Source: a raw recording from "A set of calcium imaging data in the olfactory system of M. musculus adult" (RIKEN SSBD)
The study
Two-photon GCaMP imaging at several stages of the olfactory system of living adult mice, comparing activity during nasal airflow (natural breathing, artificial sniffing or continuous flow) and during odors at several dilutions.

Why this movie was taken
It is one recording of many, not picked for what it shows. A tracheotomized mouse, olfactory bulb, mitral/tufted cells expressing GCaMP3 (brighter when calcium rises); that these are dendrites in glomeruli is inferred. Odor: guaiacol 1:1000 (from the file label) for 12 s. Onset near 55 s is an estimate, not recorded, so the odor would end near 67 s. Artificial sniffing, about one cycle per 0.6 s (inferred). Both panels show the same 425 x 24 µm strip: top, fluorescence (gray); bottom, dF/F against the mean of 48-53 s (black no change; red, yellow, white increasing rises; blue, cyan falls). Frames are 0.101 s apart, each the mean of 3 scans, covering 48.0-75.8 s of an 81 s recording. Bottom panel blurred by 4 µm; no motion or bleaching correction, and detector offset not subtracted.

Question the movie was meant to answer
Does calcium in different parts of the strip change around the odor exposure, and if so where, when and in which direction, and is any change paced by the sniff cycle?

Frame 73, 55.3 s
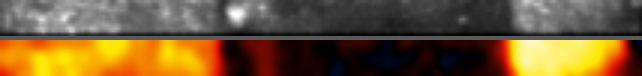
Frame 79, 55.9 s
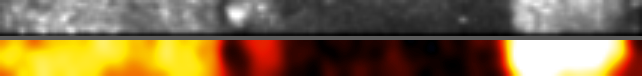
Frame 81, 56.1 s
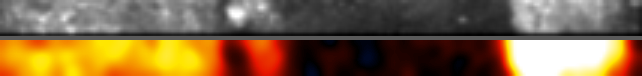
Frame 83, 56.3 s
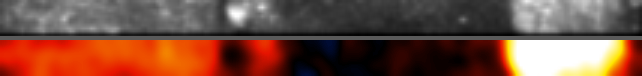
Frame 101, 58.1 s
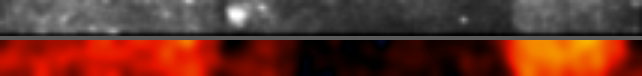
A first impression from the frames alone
One glomerulus responds most strongly, falls silent while odor probably continues, then returns to nearly 100% after the estimated odor end. Seen: the tufts light first with the near side at 55.2 s, exceed the dF/F scale by 55.9 s, reach baseline near 60 s and sit slightly below it to about 69 s. They then pulse again with growing amplitude to the end, while near-side dendrites keep following sniffs throughout. Known: strongly driven sensory neurons can enter depolarization block (PMC6045664). Inference: a high-sensitivity receptor input blocks at high guaiacol and recovers as it thins. Mitral/tufted calcium would then be non-monotonic in dose, with strong odor read as silence and a late answer in thin odor. An alternative is a second, weaker exposure (odor desorbing from tubing) reaching a glomerulus that has recovered from adaptation. My notes record the same sequence in three other trials.

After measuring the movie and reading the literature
Strongest-responding smell relay nearly silences, then returns
In four of four trials in one mouse smelling guaiacol, the most strongly driven relay unit of the olfactory bulb goes nearly quiet a few seconds into the odor, losing most of its usual response to airflow, and pulses with each sniff again 2.6 to 5 seconds after the odor appears to drop.

Cause and site are untested: these files hold no odor trace, no other dilution and no sensory-axon signal. What follows concerns one glomerulus, in four of four trials.

Each glomerulus in the mouse olfactory bulb gathers input from one type of sensory neuron. This strip crosses several, with a tracheotomized mouse sniffing artificially about every 0.6 s. The first reader noticed that the far glomerulus responds most strongly to guaiacol, goes quiet, and comes back late. That is correct.

The far patch rises with the near side at 55.2 s, peaks at dF/F 3.0 (near side 1.17), and is back near baseline by 60 s. Before odor it pulses slightly with each airflow cycle. During the silence those pulses shrink by 84-88% in all four trials, and every one of 10 sniffs per trial is smaller than the smallest pre-odor sniff. The silence is not total: a residue of 12-16% stays above noise. Pulses of half their former size, added back as a test, would have been detected. The near side pulses throughout.

Could processing have made this? Averaging three scans gives about six samples per sniff, enough for this rhythm, and the near side passes through the same averaging. Cutting the recording at 75.8 s hides how the return ends. Motion, saturation and clipping do not explain the sequence. Undoing the display gamma makes amplitudes approximate.

The near side supplies a clock. At about 67.3 s its pulses shrink and peak 20-27 degrees later in the sniff in all four trials, as expected of weaker odor. The silence starts before this and outlasts it: far pulses exceed pre-odor size only at 69.9-72.3 s. They peak 37-61 degrees earlier than the airflow pulses did, so are probably odor-driven, then move 13-23 degrees later as they grow. Thinning odor releasing an overdriven input fits this; that step is inference.

Several measurements do not fit neatly. Near-side pulses also regrow after the drop, which suggests recovery from adaptation. Near-side timing comes back 3-5 degrees in two trials, so a slight odor rise is not excluded. Baseline sinks clearly below pre-odor troughs in only two trials.

I favor loss of sensory input, by spike inactivation or peripheral adaptation. Inactivation at high odor is proposed in PMC6045664, the nearest paper opened. Inhibition within the bulb is the main rival (PMC11908152). PMC6666444, closest by title, could not be opened, nor could the likely source, whose Figure 5 or S5 may plot this series. Beyond what I read, the new part is the near-loss of the airflow response with a sniff-locked return after odor drops. A dilution series with axon imaging would decide the cause.

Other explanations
1. Bulb inhibition (interglomerular or presynaptic), about 20%. For: non-monotonic mitral/tufted glomeruli have been modelled that way (PMC11908152); a third patch goes quiet while the far one returns. Against: near-side drive drops at about 67.3 s but the silence lasts 2.6-5 s longer, and near and third patches keep pulsing during it. Slow presynaptic inhibition confined to this glomerulus is not excluded. 
2. Time-based recovery from adaptation plus leftover odor, rather than release by falling concentration, about 25%; overlaps the main explanation. For: near-side regrowth in 4 of 4. Needs a dilution or duration series; cannot be run. 
3. A second rise of odor, under 10%. Against: near-side peaks stay late after 68.5 s in 4 of 4. They end 2 and 3 degrees later in trials 6 and 8; in trials 9 and 10 they first move later, then come back 3-5 degrees from their latest value, against the 20-27 degrees a full return would need. That small drift, with near-side regrowth, leaves a slight rise possible. 
4. Artefact of motion, bleaching, saturation or display, under 3%. 
5. Postsynaptic block in mitral/tufted cells, about 5%: sustained depolarization should keep dendritic calcium high, yet it returns to or below baseline.

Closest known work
Nearest opened: PMC6045664 (passages read). It proposes that sodium-channel inactivation limits sensory neuron spikes at high odor. Same mechanism; it images axons, and the passages read show no near-silence with a post-odor return. 
PMC11908152 (passages read): nearly half of mitral/tufted glomeruli respond non-monotonically to concentration, the more sensitive ones more so. Attributed to bulb inhibition and stated not to be rapid adaptation; no return after offset in the passages read. 
PMC5951802 (passages read): glomeruli decay to about 40% during 30 s odor; partial, no return in the passages read. 
PMC4585128 (passages read): 30 s odor habituates glomeruli for minutes through reduced peripheral input; partial, recovers over minutes. 
PMC8474650 (passages read): the bulb adds to adaptation; repeated pulses, not sustained odor. 
Possibly nearer but not opened: Lecoq, Tiret and Charpak 2009, 'Peripheral adaptation codes for high odor concentration in glomeruli', PMC6666444, not in the open collection; content not checked. 
Left as new relative to what was opened: loss of most of the airflow response together with a sniff-locked return after odor drops.

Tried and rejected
Motion, saturation, black clipping and bleaching as causes. A change in artificial sniffing: near-side pulses continue at the same 1.66 Hz. Second odor rise: disfavored by near-side peak timing. Return as restored airflow response: disfavored, peaks come earlier than pre-odor airflow pulses (4 of 4). My own claim of complete silence: rejected by a check, which finds a sniff-locked residue of 12-16%. Far baseline against peak F gave r = -0.72 over four trials, too few to use. Within-sniff waveforms were too coarse (6 samples per sniff) to show truncated firing. Ten searches found no report of this full sequence.

